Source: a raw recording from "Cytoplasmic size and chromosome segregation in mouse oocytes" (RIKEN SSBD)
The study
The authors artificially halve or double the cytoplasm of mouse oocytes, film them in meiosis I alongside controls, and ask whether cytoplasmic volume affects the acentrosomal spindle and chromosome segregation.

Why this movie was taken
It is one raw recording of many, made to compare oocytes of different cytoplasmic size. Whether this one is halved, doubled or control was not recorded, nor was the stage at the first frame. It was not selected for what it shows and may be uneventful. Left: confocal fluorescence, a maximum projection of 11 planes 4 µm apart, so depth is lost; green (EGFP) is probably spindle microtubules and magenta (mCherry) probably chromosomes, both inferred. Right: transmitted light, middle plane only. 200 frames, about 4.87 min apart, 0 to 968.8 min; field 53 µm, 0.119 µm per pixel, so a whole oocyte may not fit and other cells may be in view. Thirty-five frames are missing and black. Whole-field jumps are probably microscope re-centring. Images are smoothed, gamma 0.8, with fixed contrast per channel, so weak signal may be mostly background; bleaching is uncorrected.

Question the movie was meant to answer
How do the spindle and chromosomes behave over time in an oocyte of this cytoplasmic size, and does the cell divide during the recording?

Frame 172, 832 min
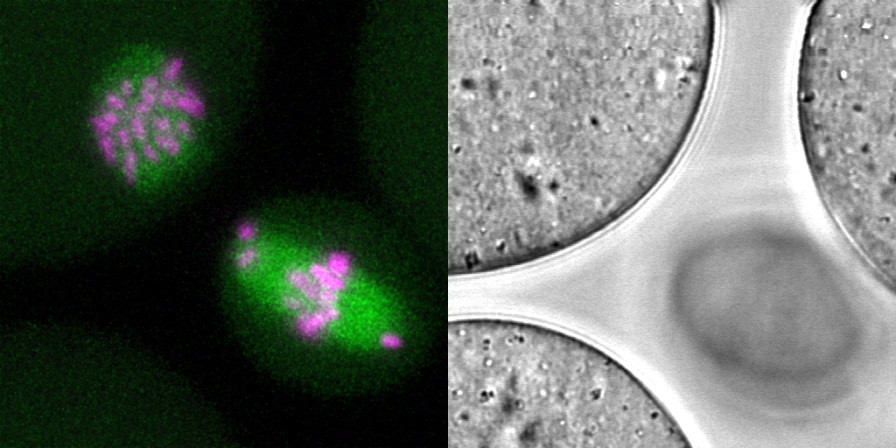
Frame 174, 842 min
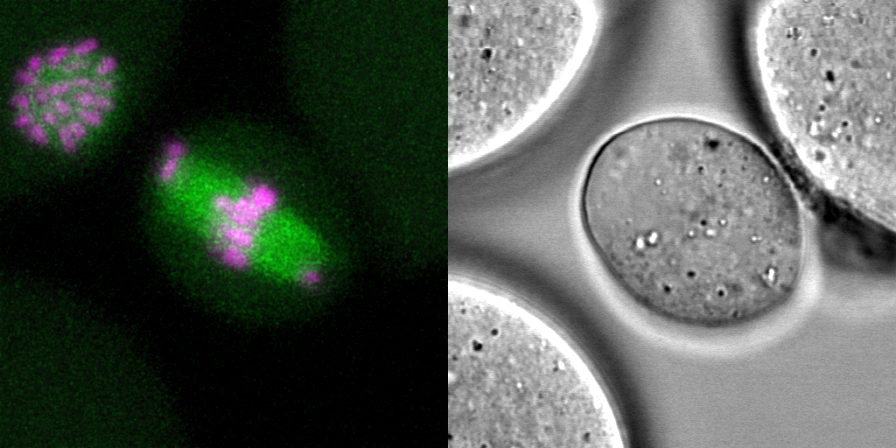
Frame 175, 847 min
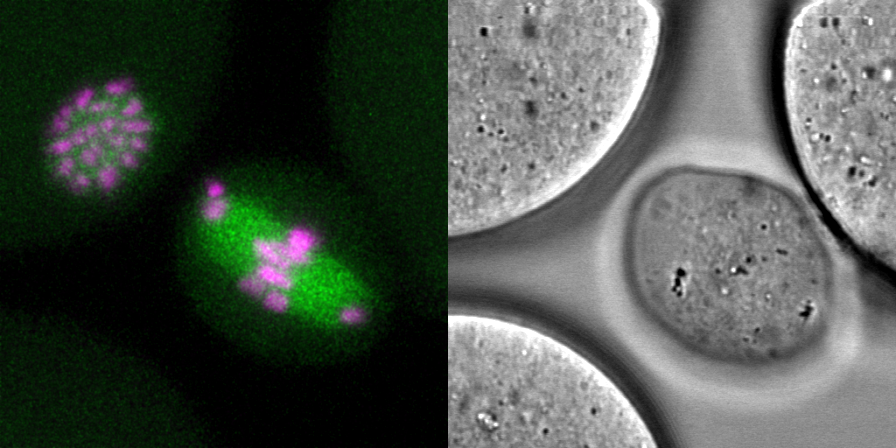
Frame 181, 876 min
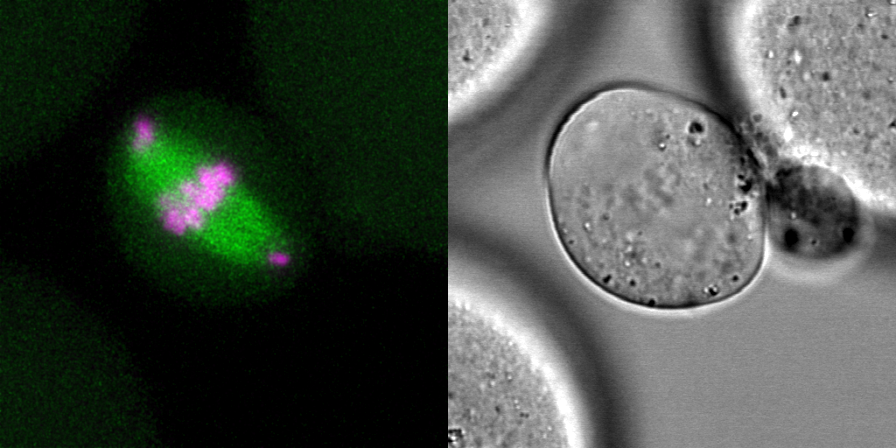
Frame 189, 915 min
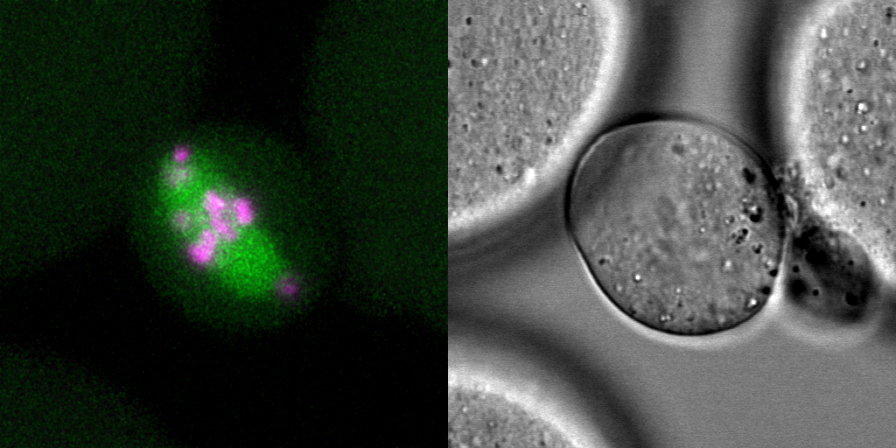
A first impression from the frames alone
A spindle almost as long as its cell: length hardly scales down in a polar-body-sized cell. Seen: the small cell is about 25-26 µm wide and holds a bipolar spindle about 20-22 µm long. The oocyte's second spindle measured about 20-21 µm in side view, in a cell about 60 µm across. By diameter the volumes differ more than tenfold, yet the lengths are nearly equal and the chromatin signal is similar. Known: spindles in many small embryonic cells shorten with cell volume. Inference: in this range chromatin amount or inherited cytoplasmic composition may set length more than volume does, with the cell boundary as the only limit. This extends the study's size question beyond halving and doubling. The parent of the small cell is unknown, and both lengths are projections.

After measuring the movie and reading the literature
One tiny cell carries a full-length spindle
In one movie a small cell about 25 µm wide, probably a polar body cast off by a mouse oocyte, held a spindle about as long in projection as the egg's own, but only one of the three small cells that could be examined did so, and published work already argues that cell volume is not the main control of spindle length in mammalian oocytes.

The claim that would make this finding new, that a polar-body spindle keeps its length independently of cell size, needs 3D lengths in several tracked polar bodies and a change of cell size. Neither is possible with these projections, and the count is against it: 1 of 3 small cells examined has such a spindle.

What is seen is solid for that one cell. It is about 25-26 µm across in transmitted light and its spindle measures 20.3 µm at half-maximum green, 19.7-20.8 in 9 frames. The followed oocyte, about 58-61 µm across, had a meiosis II spindle of 18.7 µm in side view and a meiosis I spindle of 22.7 µm. The order of the small cell and meiosis II holds at three thresholds. Projection can only shorten either spindle, so it cannot have lengthened the small one, but the oocyte's true length could be greater than measured.

Shape differs more than length. The small spindle is narrower, 8.1 against 10.7 µm, and brighter, with a larger summed signal. Magenta is nearly equal in shared frames (ratio 1.0-1.1), which fits a first polar body with one half-set of paired chromosomes. These sums come from maximum projections and drift with focus, so they are rough.

The mechanism is inferred. Inherited oocyte-type cytoplasm is reasonable. Chromatin as the cause is untested, since both cells have similar amounts. The boundary may matter: the spindle spans about 80% of the cell, three chromosome groups sit at or near its ends, and it bends and shortens to 18-19 µm. It is not an ordinary metaphase.

Evidence against generality: the L18 small cell has irregular microtubules 13-16 µm long and collapses; the L28 polar body shows no distinct spindle while in view; and the larger L28 oocyte, which began with two nuclei, has a longer meiosis II spindle of up to 24.6 µm, so length is not plainly fixed, though its chromosome content confounds this.

The dataset abstract does not mention it; the paper could not be read. The nearest work opened, PMC4728387, already concludes that ooplasmic components rather than volume set meiotic spindle size in mammalian oocytes. PMC4757572 found that length rises with volume in blastomeres, and cites a study in which removing cytoplasm did not shorten the spindle. What remains is one unexpected example in a polar-body-sized cell: a real observation, a modest new case of a known kind.

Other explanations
Rivals 1, 2 and 5 can act together with the best explanation, so figures do not sum to 100%.
1. Over-elongated or boundary-limited spindle rather than an intrinsic meiosis II length: about 40% as a contributor. For: end chromosomes lie near the cell edge, length is about 80% of cell diameter, it bends and shortens. Against: a central chromosome mass persists from frame 172 to 200, about 135 min, without segregating.
2. Abnormal or degenerating polar body with unusually stable microtubules: about 30% as a contributor. For: brighter spindle, misplaced chromosomes, collapse of the L18 cell. Against: still bipolar with condensed chromosomes at the end.
3. Oocyte fragment or halved oocyte with meiosis I chromosomes: about 7%. Against: one tenth of the volume or less, and magenta not doubled.
4. Projection hides a real difference: about 20%. Tilt shortens both spindles; the oocyte's was taken from side views but its 3D length is unknown, and it could be longer than the small cell's.
5. Depth or focus explains part of the brightness gap: about 35%. Magenta in the same frames differs by only 0-10%, which argues against all of it; the drift in the oocyte's own magenta sum argues for caution.

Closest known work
Nearest opened: PMC4728387 (passages), mouse-pig germinal vesicle exchange; concludes that ooplasmic components, not cytoplasmic volume or nuclear material, set meiotic spindle size in mammalian oocytes. Same: the core inference. Differs: whole oocytes of two species, no polar body. What is left as new is one polar-body-sized example.
PMC4757572 (opened): fused or enucleated 2-cell mouse blastomeres; spindle length rose with volume (32 to 41 µm for a tripling), chromosome number did not set length but went with width. Its Discussion cites Courtois 2012 that removing much cytoplasm did not shorten the spindle. Same: weak dependence at small size by that citation. Differs: mitosis, larger cells, and length there did grow with volume.
PMC3413348 (Courtois 2012): tried, not in the collection; known only by that citation.
PMC4004590, PMC4094345 (frog volume scaling): tried, not available; known only as cited in PMC4728387, that volume changes drive spindle scaling; the contrast.
PMC8774166 (passages) and PMC3179692 (passages): nothing on polar-body spindle length in the passages returned.
Ten title-and-abstract searches gave no polar-body spindle-length measurement.

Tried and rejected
Not the main cause: half-maximum threshold (same order at 30, 50, 70%); green saturation (none); doubled chromosomes (ratio 1.0-1.1).
Dropped: the claim in my first draft that the two cells' free green backgrounds are equal. The local rings read 0.11 for both in frame 172, but the oocyte's read 0.07 in frames 131-135 and the small cell's 0.11-0.12, and in a small cell the ring can include spindle blur; free tubulin cannot be compared.
Discarded fits: green masks that merged with neighbouring oocytes; circle fits at frames 60-85 with residuals over 1.4 µm; L18 spindle fits from frame 185, which caught the whole cell or its neighbours.
Failed: tracing the parent; the followed oocyte's polar body moves over or under the oocyte by frames 120-125, and another magenta body is at the field edge in frame 100.
Ambiguous: L18's small cell also had more green than its oocyte (39-46 v 20-33, frames 141-144), but that oocyte was only rebuilding its spindle.

